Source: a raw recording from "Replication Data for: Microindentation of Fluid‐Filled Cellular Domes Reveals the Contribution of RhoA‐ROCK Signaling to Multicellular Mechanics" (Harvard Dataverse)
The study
The authors indent fluid-filled domes, places where a cultured cell monolayer lifts off the dish, with a micro-tensiometer to test what RhoA-ROCK signalling does in multicellular mechanics. Cell type and species are not stated; a lab sheet suggests iPSC-derived choroid-plexus-like epithelium (inferred).

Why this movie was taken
It belongs to a permeability assay with 4 kDa dextran, in which nine fields were each recorded twice at '0hr' and twice at '2hr' of Rho activation, with no untreated time-matched control. This is field 2, third of four recordings, labelled '2hr' (Rho Activator II, inferred; dose unknown) and begun 160 min after the first baseline began. Live monolayer, top view. Grey is 488 nm-excited fluorescence, inferred to be the dextran; darker areas then have less dye in the optical section. There is no recorded cell label, domes are not annotated and the bright specks are unidentified. Single confocal plane, 4x/0.2 NA, 3.04 µm/pixel, field 3.1 mm wide; 7 frames, 86 s apart, 0 to 518 s. Dextran and drug addition times are not recorded; no stimulus is recorded during the movie. Contrast is fixed within the movie, with the brightest specks clipped; brightness cannot be compared between movies.

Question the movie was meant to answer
At nominally 2 h of Rho activation, does the distribution of dextran fluorescence across the monolayer change over about 9 min, and if so, where?

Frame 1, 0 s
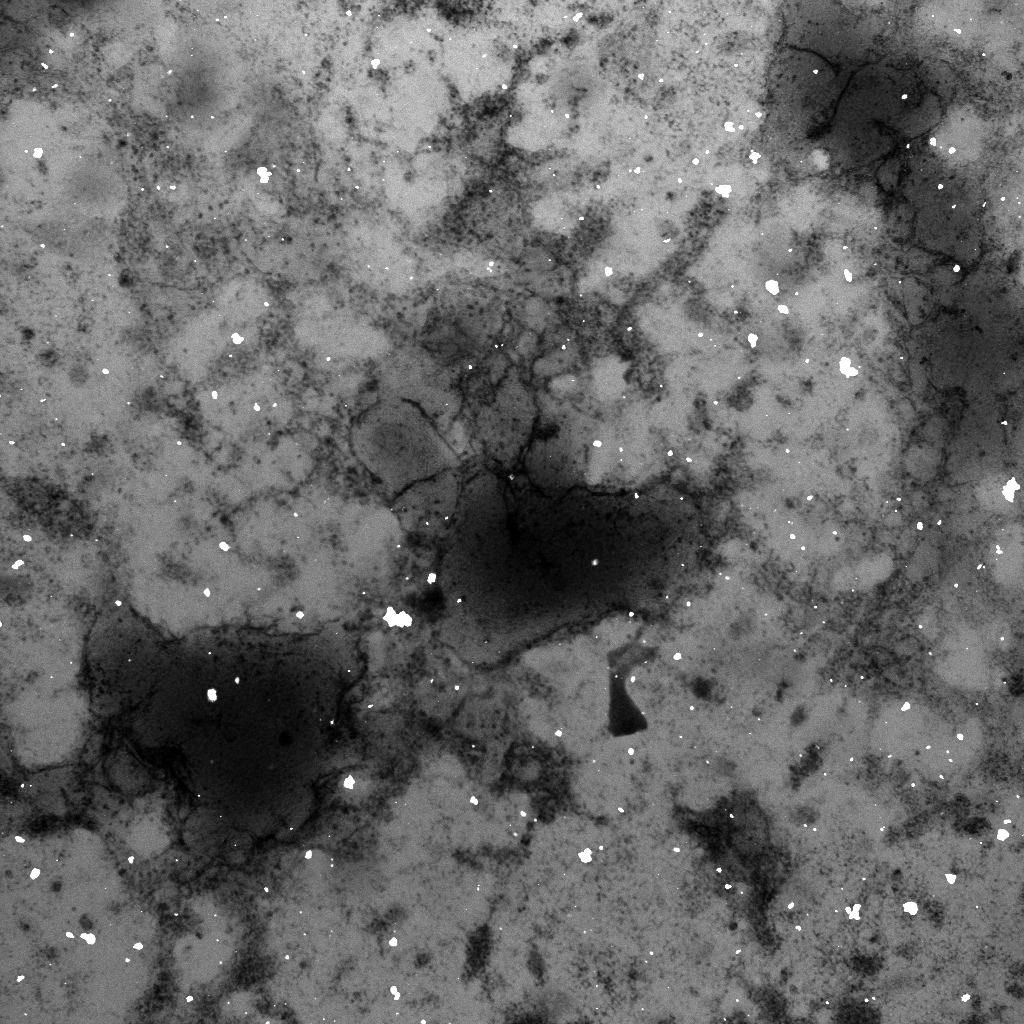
An epithelial monolayer separates the medium above from the thin space beneath. Tight junctions seal neighbouring cells, and in dome-forming epithelia, ion pumping draws water under the sheet until it lifts into fluid-filled blisters. RhoA-ROCK signalling raises myosin activity. That tenses the sheet and, in intestinal epithelium, contraction of the junctional actomyosin ring can open a paracellular leak (PMC7278945). Dextran of 4 kDa is small enough to report such a leak, so the movie asks whether dye redistributes over 9 min, nominally 2 h into Rho activation.

At this moment the dye is distributed very unevenly. Several dark regions, the largest roughly 0.8 mm across, hold little of it. They darken gradually inward and are partly rimmed by thin dark lines, as expected if raised domes of dye-poor fluid displace labelled medium from the optical section and the sheet creases at their margins. That identity is a guess, since thick or piled-up cells could also exclude dye. Roughly cell-sized dark speckle between the smooth, dye-rich patches is probably cell bodies excluding dextran.

If these are domes, some dye exclusion persists this late. One frame cannot show whether dextran is entering them, and without an untreated control, later changes could not be assigned to Rho.

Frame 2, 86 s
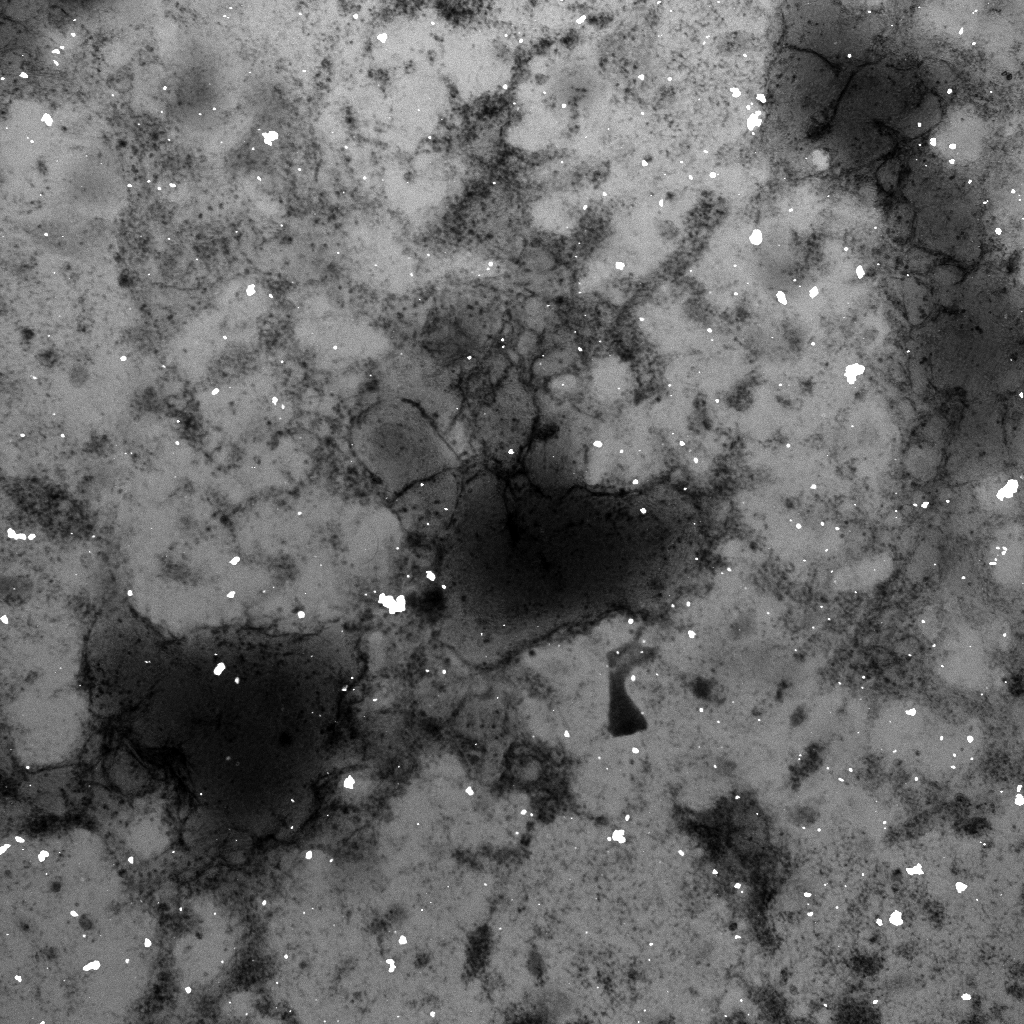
The monolayer holds its dye pattern over this first interval. The large dye-poor regions keep their extent, inward darkening and dark creased rims, and nearly all the cell-sized speckle between them stays in register, so no dextran filling, dome collapse or sheet contraction is visible. Freely diffusing 4 kDa dextran would spread roughly 200 µm in 86 s, so these persistent margins suggest that something restricts exchange, such as sealed junctions, or that cells or fluid simply occupy the space. A slow leak could still go undetected.

What does move is loose material. In the upper half several large bright particles travel together, upward or up and right, by about 100 to 200 µm, while the largest particle, left of the central region, moves only about 50 µm. One particle shifts about 80 µm within the lower-left dark region. At 1 to 2 µm/s while the creases stay fixed, this is probably debris or dye aggregates carried by fluid, not cells migrating. One dark, dye-excluding body about 45 µm wide, to the upper right of the central region, also shifts about 70 µm, so it is not part of the fixed speckle and may be a detached cell or small clump. A few particles barely move and may be stuck to the sheet.

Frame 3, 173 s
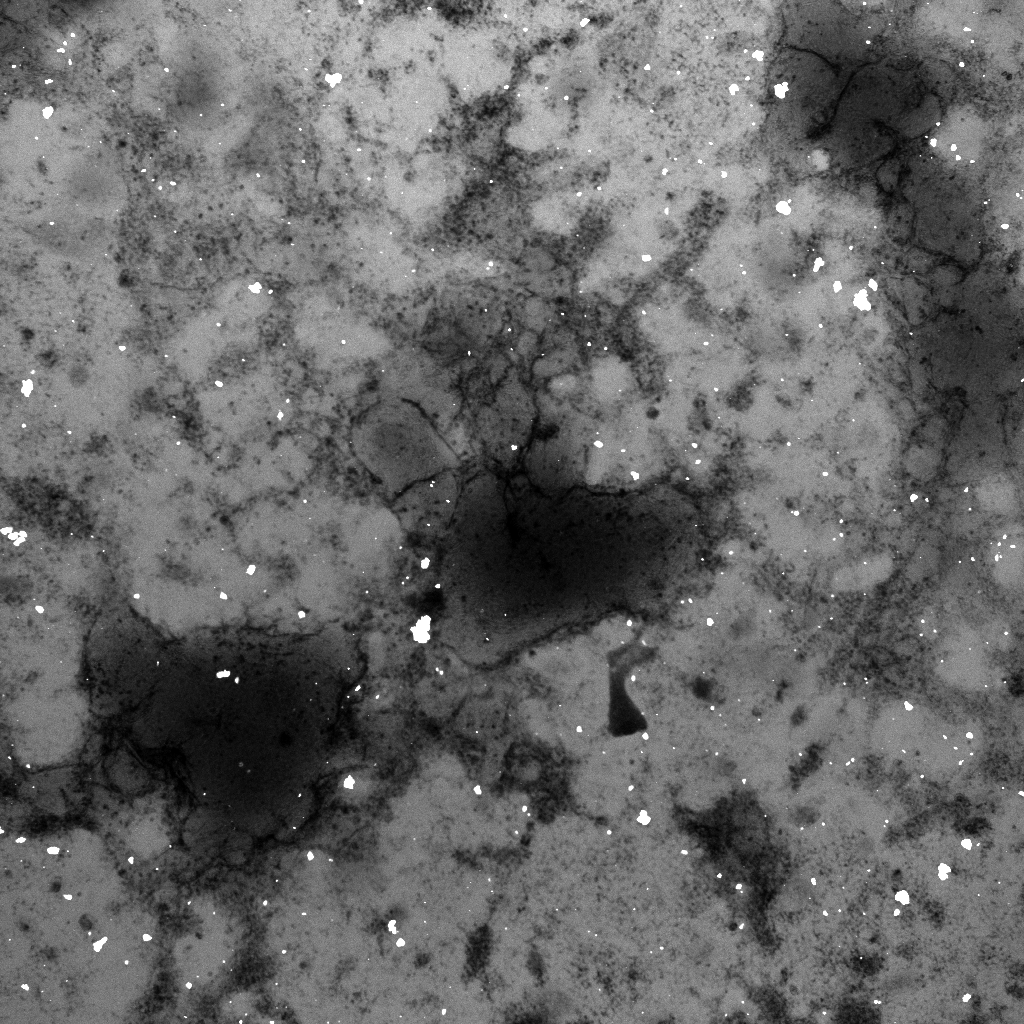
The monolayer still keeps most dextran out of the large dye-poor regions about three minutes in. Their creased margins, inward darkening and neighbouring speckle stay in register, so I see no flooding, collapse or contraction. A small local change is beginning, though: the upper-left margin of the lower-left region is about 3% brighter than at the start, relative to the bright sheet, while the creased network above the central region is about 2% dimmer. Slow dye entry could brighten the first, but opposite signs in neighbouring areas fit a sheet that sinks slightly in one place and rises in another at least as well.

The fluid moves much faster. In the upper half, several large particles travel together toward the upper right, some apparently by 100 to 250 µm, while lower ones drift mostly rightward. Shared direction within each area suggests slow convection of the medium at roughly 1 to 3 µm/s, which would carry dissolved dextran too. The drifting dark body moves about 65 µm and now lies separate in a dye-rich patch, as expected of a loose cell or clump.

The large particle in the lower-left dark region mostly turns in place, while two faint specks nearby shift together by about 40 µm. With so thick an optical section, these could lie above a dome, so they are not evidence of entry.

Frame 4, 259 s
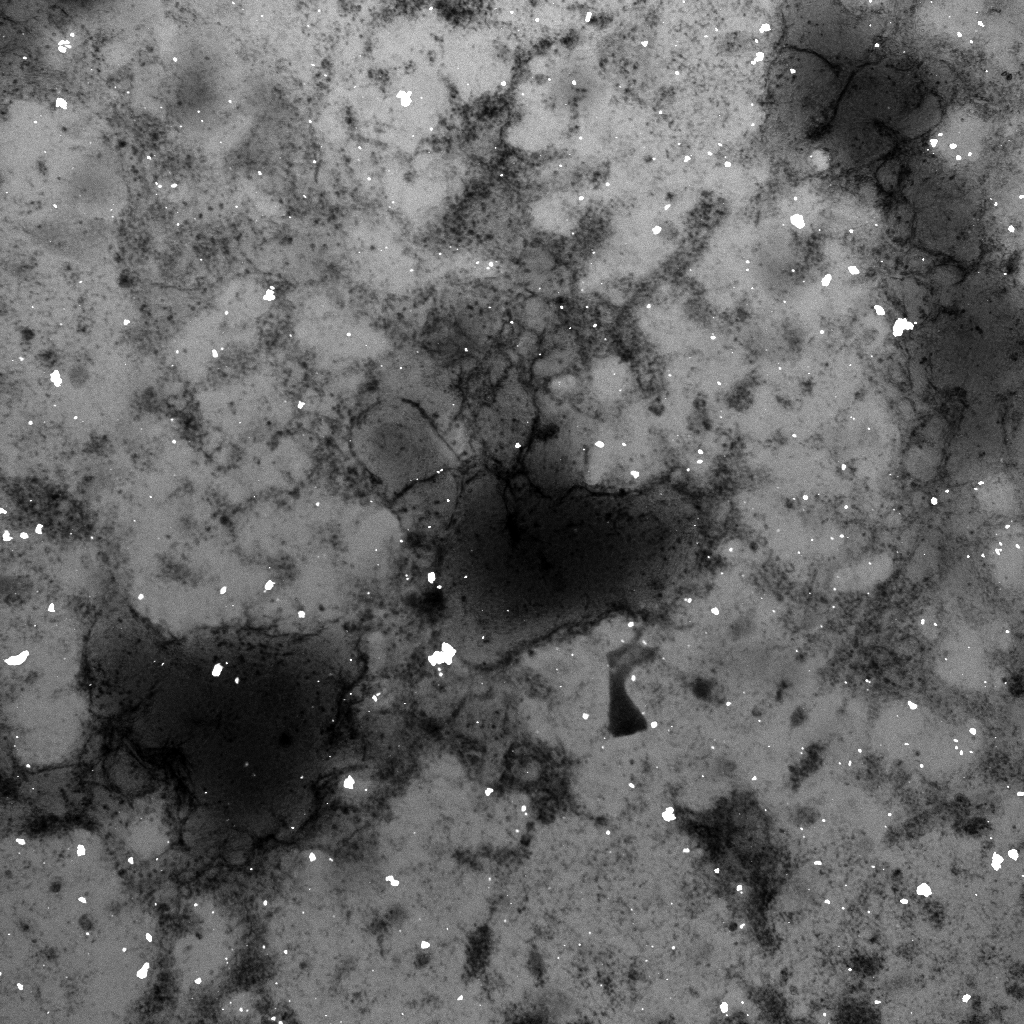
The monolayer is still holding its overall dextran pattern halfway through the movie. The large dye-poor regions keep their inward darkening, creased margins and even the small dark spot inside the lower-left one, so I see no flooding, collapse or contraction. The slow local trend continues: the upper-left margin of the lower-left region is now about 5% brighter than at the start and the network above the central region about 3% dimmer, while the bright sheet just outside that margin has not changed. Such a steady, patchy change is consistent with a slow shift in sheet height or a slow leak, not with a sudden opening.

The fluid keeps moving, but its direction has changed. In the upper right, large particles that earlier headed up and right now mostly travel down and right, by about 50 to 140 µm, while those lower down still drift mainly rightward. Such turning is more like unsteady convection of the medium, perhaps thermal or from handling, than directed transport by the cells. The loose dark body slows to about 20 µm.

Over the lower-left dark region, the large particle turns again and the faint specks shift only about 20 µm. This slower drift could mean sheltered fluid or loose attachment to the sheet; it does not show on which side of the sheet they lie.

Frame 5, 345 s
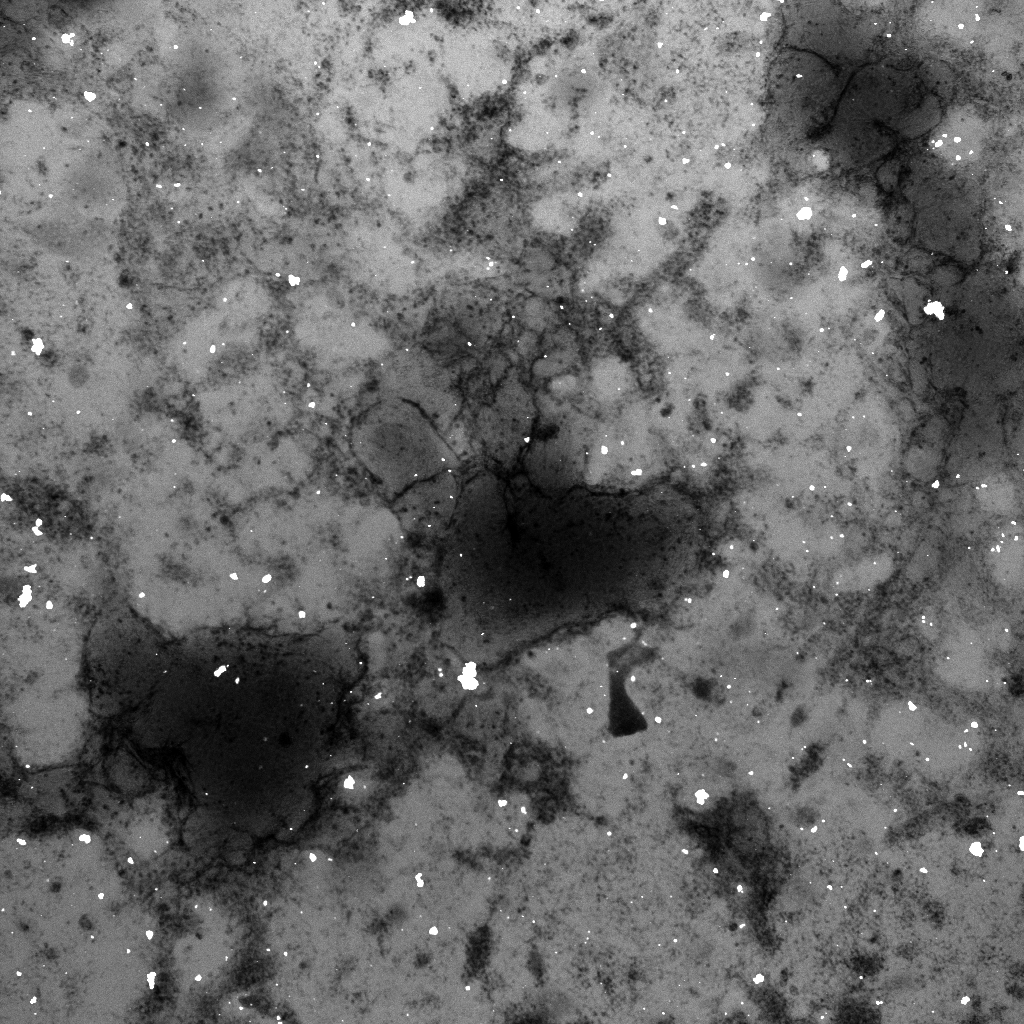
The monolayer still preserves its broad dextran pattern, but the dye-poor regions are lightening slowly. The cores of the lower-left and central regions are now about 7 to 8% brighter than at the start, because they began so dark; this closes only about 1% of their difference from the bright sheet. No bright front moves inward, and the creased margins stay in register. By now freely diffusing 4 kDa dextran would have spread about 400 µm, about the radius of the largest region, so this persistence argues against a broad open connection to the medium. The small rise could be dye crossing the sheet, labelled medium gained above a slowly sinking dome, or slight focus drift.

The sheet also appears mechanically steady in its plane. Several particles beside the lower-left region and elsewhere barely move while neighbours drift, so they are probably stuck to the surface, and they show no local contraction or stretching.

The fluid keeps turning. Large particles in the upper right head up and right again, the largest by about 110 µm, while the largest particle, beside the central dark region, drifts down and right by about 100 µm. This reversal strengthens the case for unsteady convection.

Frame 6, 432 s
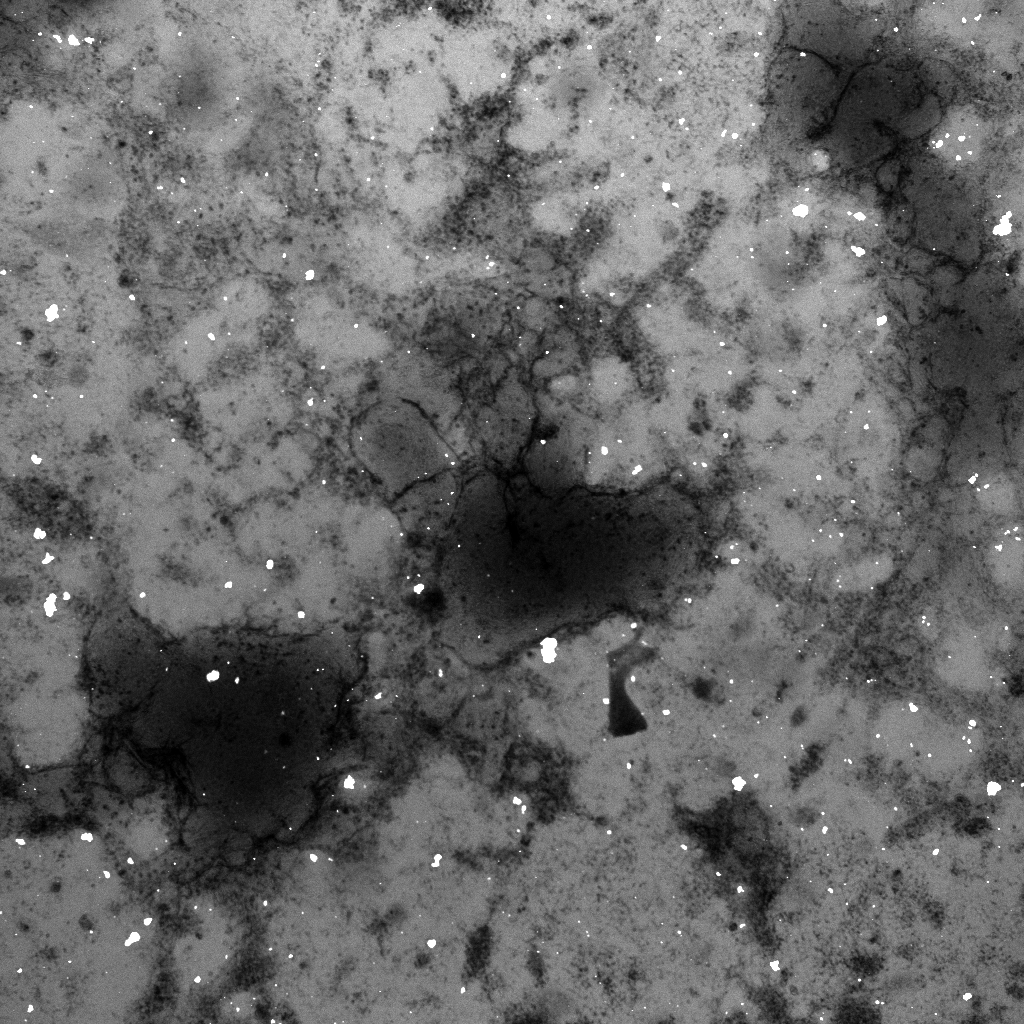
The monolayer still maintains the separation between dye-rich and dye-poor spaces, with a slow drift superimposed. The upper-left margin of the lower-left region is about 9% brighter than at the start and the dark cores of that region and the central one have risen by a similar fraction, while the smaller, partly creased compartment beside the central one is flat. Creases and speckle stay in register, so I see no flooding, collapse or contraction.

That excludes rapid flooding more than it excludes a leak. If these are domes, dextran would enter mainly through the cell sheet, and paracellular permeability and dome height would set the filling time. As a guess, 10⁻⁶ cm/s into a 100 µm-high dome would replace about 4% of the difference by now; the cores have gained only about 1%. Even if all of that were entry, permeability would be nearer 2 × 10⁻⁷ cm/s under the same assumptions, and some or all of it may instead be slow change in sheet height or focus.

Medium flow continues: the large particle below the central region travels about 250 µm right and slightly up, and the one in the upper right about 330 µm up and right, near 4 µm/s. A faint dark strip about 130 µm long appears near the left edge where the sheet was even before, probably loose cell material drifting into the optical section. Over the lower-left region, the large particle shifts only about 20 µm and its neighbour stays put, suggesting loose attachment or sheltered fluid.

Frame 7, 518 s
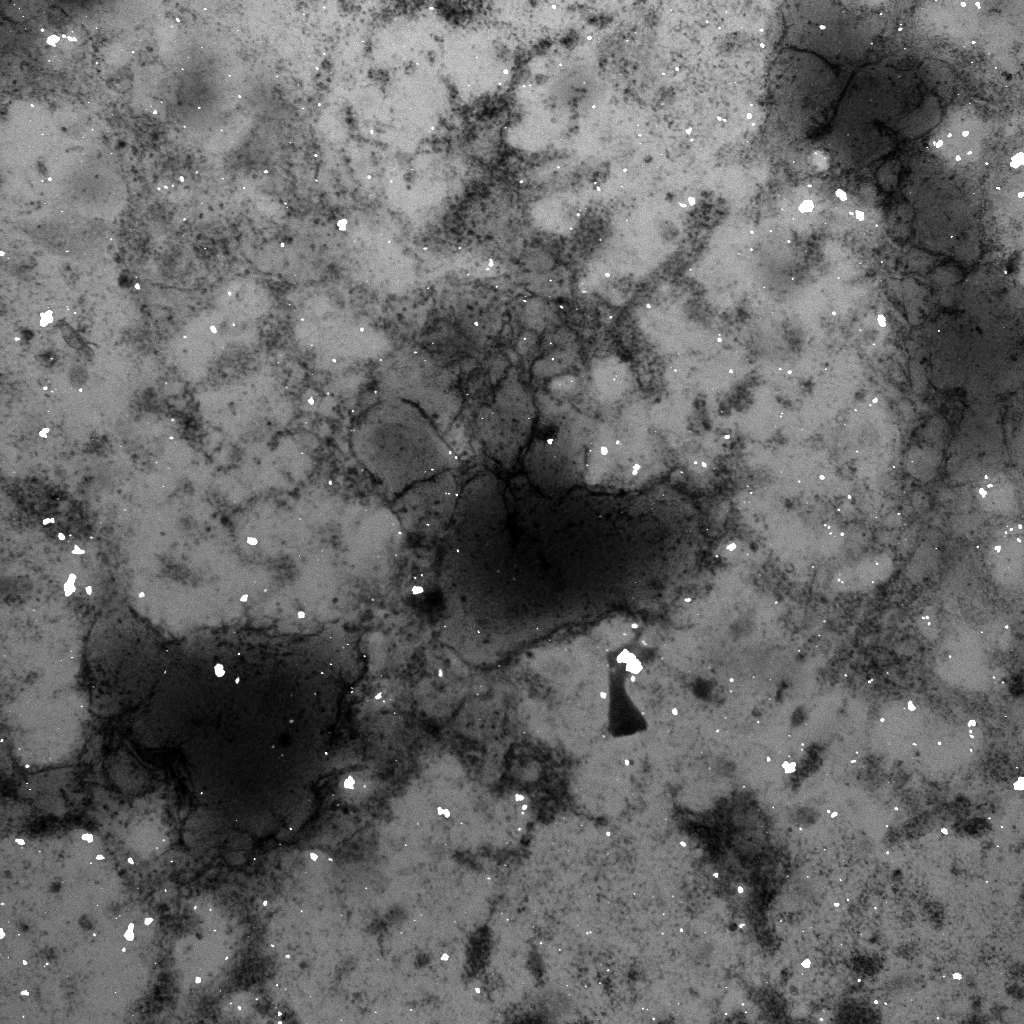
The monolayer ends the movie with its broad dextran pattern intact but slightly softened. The cores of the lower-left and central regions are about 10% brighter than at the start, only about 1% of their difference from the bright sheet, and the lower-left region's upper-left margin has also gained about 10%, closing roughly 6% of its difference from the sheet outside. The network above the central region is about 5% dimmer. Rims and fixed speckle stay in register, so there is no flooding, collapse or contraction. Opposite changes in nearby patches suggest that sheet height is shifting slowly; untreated domes in other epithelia also swell and shrink slowly (PMC10690596). Slow dextran entry remains possible. If RhoA has raised myosin tension, the frames show shape, not tension.

The medium still flows. The largest particle travels about 250 µm right and slightly down, crossing onto the sharp-edged dark wedge below the central region. The wedge does not shift, so it is probably fixed to the sheet, or is a fold in it, with fluid moving above. The dark strip near the left edge, now sharper and with a net-like texture, has moved about 150 µm and turned, so it is loose, perhaps a shed piece of sheet or debris. Particles farther right move about 150 to 200 µm, up or up and right, while the one over the lower-left region shifts only about 25 µm.

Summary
An epithelial sheet controls what passes between the medium and the space beneath it. Tight junctions limit paracellular dextran, and in dome-forming epithelia ion pumping drives fluid under the sheet and lifts it. RhoA-ROCK signalling raises myosin tension, which in intestinal epithelium can open junctions (PMC7278945).

Here the sheet kept one broad dextran pattern from 0 to 518 s. Three large dye-poor regions and a smaller, partly creased one kept their extent, inward darkening and rims, and the fixed speckle stayed in register. No flooding, collapse or contraction was visible. Beneath that steadiness, the lower-left and central regions lightened slowly while the network above the central region dimmed. These regions are probably domes, but thick or piled-up cells could also exclude dye.

The medium was not still. Particles drifted at roughly 1 to 4 µm/s, and in the upper right their direction turned by 259 s and again by 345 s, which suggests unsteady convection. About 16% of bright particles stayed within 8 µm over the first interval and about 33% over the last, so more were coming to rest, probably settling on the sheet. A dye-excluding body about 45 µm wide drifted throughout, and a larger dark strip entered by 432 s; both are probably loose cells or debris.

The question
The dextran distribution did change, but only slightly and locally. Relative to the bright sheet, the lower-left and central cores rose about 10%, which is about 1% of their difference from that sheet. The upper-left margin of the lower-left region, some 0.4 mm long, rose about 10%, and a patch about 0.2 mm across above the central region fell about 5%. The changes were steady, with no temporary filling or collapse. The upper-right dye-poor region and the small compartment changed by about 1% or less in most places.

This argues against rapid flooding and large shape changes. Slow dextran entry, slow dome height change or slight focus drift could each explain the brightening; the nearby dimming favours some height change. Baseline recordings of two other fields, before Rho activation, show dye-poor cores rising by similar small fractions of their contrast (roughly 0.4 to 1.5%), so nothing here can be assigned to Rho. There is no untreated time-matched control, and absolute brightness cannot be compared with the baseline.

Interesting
1. Branching creases converge on the upper edge of the central dye-poor region and stay fixed, while the network they cross dims about 5%. The sheet there may be rising or thickening, and the creases could be buckles left by earlier dome deflation, anchored folds, or cell ridges. I am confident of the pattern and the dimming, not the cause. Z-stacks with membrane, F-actin and phospho-myosin labels, plus hours of imaging before and after the drug, would test this.

2. The lower-left region brightens most along one margin, by about 10% in 9 min, with no change in the sheet just outside. A local leak, or the edge of a dome settling, would both do this; slow swelling and shrinking are known in untreated domes (PMC10690596). I am confident of the brightening. Repeated z-stacks with an impermeant larger dextran of another colour would separate dye entry from height change.

3. Small clusters of particles linger in dye-rich patches beside the upper-right dye-poor region, and one patch gains particles, from two at the start to five by 173 s and at the end. The patches may be pits between raised areas where particles settle and flow is slow. I am moderately sure of the retention, less of the pits. Mapping height and bead speed together would test it.

